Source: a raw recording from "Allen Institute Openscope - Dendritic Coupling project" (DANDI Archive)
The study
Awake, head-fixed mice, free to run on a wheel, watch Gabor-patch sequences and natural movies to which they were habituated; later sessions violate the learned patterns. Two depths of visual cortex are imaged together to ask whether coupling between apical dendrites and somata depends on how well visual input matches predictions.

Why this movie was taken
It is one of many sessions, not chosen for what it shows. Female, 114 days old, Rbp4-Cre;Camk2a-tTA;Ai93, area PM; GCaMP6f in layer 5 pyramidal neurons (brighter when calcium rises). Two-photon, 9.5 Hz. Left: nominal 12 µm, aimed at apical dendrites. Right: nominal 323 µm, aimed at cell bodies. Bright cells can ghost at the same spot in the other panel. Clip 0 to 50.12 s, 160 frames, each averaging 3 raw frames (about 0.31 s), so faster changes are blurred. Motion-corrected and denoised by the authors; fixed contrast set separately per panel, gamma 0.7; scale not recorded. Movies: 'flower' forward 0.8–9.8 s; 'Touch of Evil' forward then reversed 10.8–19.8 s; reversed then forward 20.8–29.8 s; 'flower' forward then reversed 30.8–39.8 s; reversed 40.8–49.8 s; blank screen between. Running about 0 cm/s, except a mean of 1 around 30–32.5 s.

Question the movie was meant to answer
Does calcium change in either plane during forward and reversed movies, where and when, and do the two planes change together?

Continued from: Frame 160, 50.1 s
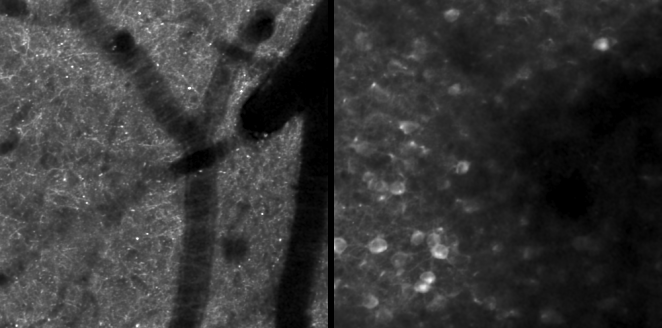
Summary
Layer 5 pyramidal neurons combine input to basal dendrites with input, much of it feedback, to apical tufts. Spikes at the soma and calcium spikes in the apical dendrite can trigger each other, as other work shows. Here most neurons held a steady calcium level while a few fired briefly in turn. Between these events, many tuft branches and a few deep cells rose together, broadly at 11.3, 17.3–17.7, 31.2–35.6, 44.8–45.1 and 48.9 s and on a smaller scale at 3.5, 8.8, 19.5, 25.8 and 27.7 s. At 17.3 s one soma burst and calcium filled its basal dendrites. Thin processes usually dimmed before somata, in line with slower somatic signals in V1 (PMC6974354), though continued spiking also fits. From 31 to 38 s the fine meshwork of both planes was raised as well. By 50.1 s both planes were close to their starting level.

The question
Partly answered. Calcium changes in both planes during forward and reversed playback, in scattered tuft branches, often near the upper vessels, and in a small, changing set of deep cells. The planes often change together, and some pairs recur: the same branches rose with the same deep structure at 3.5, 10.1 and 19.2 s; 13.2 and 43.8 s; 31.5 and 45.1 s; 32.2 and 34.4 s; and 44.8 and 47.9 s. These probably are single neurons, with rises and falls matched to about a frame. Somata also fired without visible tuft partners (14.8, 28.7, 41.9 s), as expected if weaker bursts fade before the tuft. One tuft set began a frame before a soma at 17.0 s, but their link is unproven. No direction effect is established: broad rises came in both directions. Three of five movie onsets and two of three probable switches were followed by activity within about 0.6 s, which single presentations cannot separate from chance.

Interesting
First, recurring pairs let tufts be matched to deep processes by timing alone. The web at 31.5 s followed a slanting process, probably a trunk, both times, not the saturating soma beside it. Confidence is good for four pairs and lower for the first, and anatomy is untested. Tracing the trunks between the planes would settle it.

Second, one soma stayed saturated from 31.5 to about 33.4 s and rose again at 36.6 s, while others fell within about a second. It probably kept firing through several tuft episodes, perhaps through recurrent drive or plateau potentials. Confidence is moderate, since saturation hides its time course. Targeted electrical recording and repeated trials would test this.

Third, joint episodes clustered between 31.2 and 35.6 s on top of raised meshwork in both planes. Fluctuating arousal could open windows for tuft activity. Slight running overlapped only the start; in another session of this mouse a similar long rise surrounded slow running, while in a third, broad tuft rises came without running. Pupil recording and blank-screen sessions could test it.

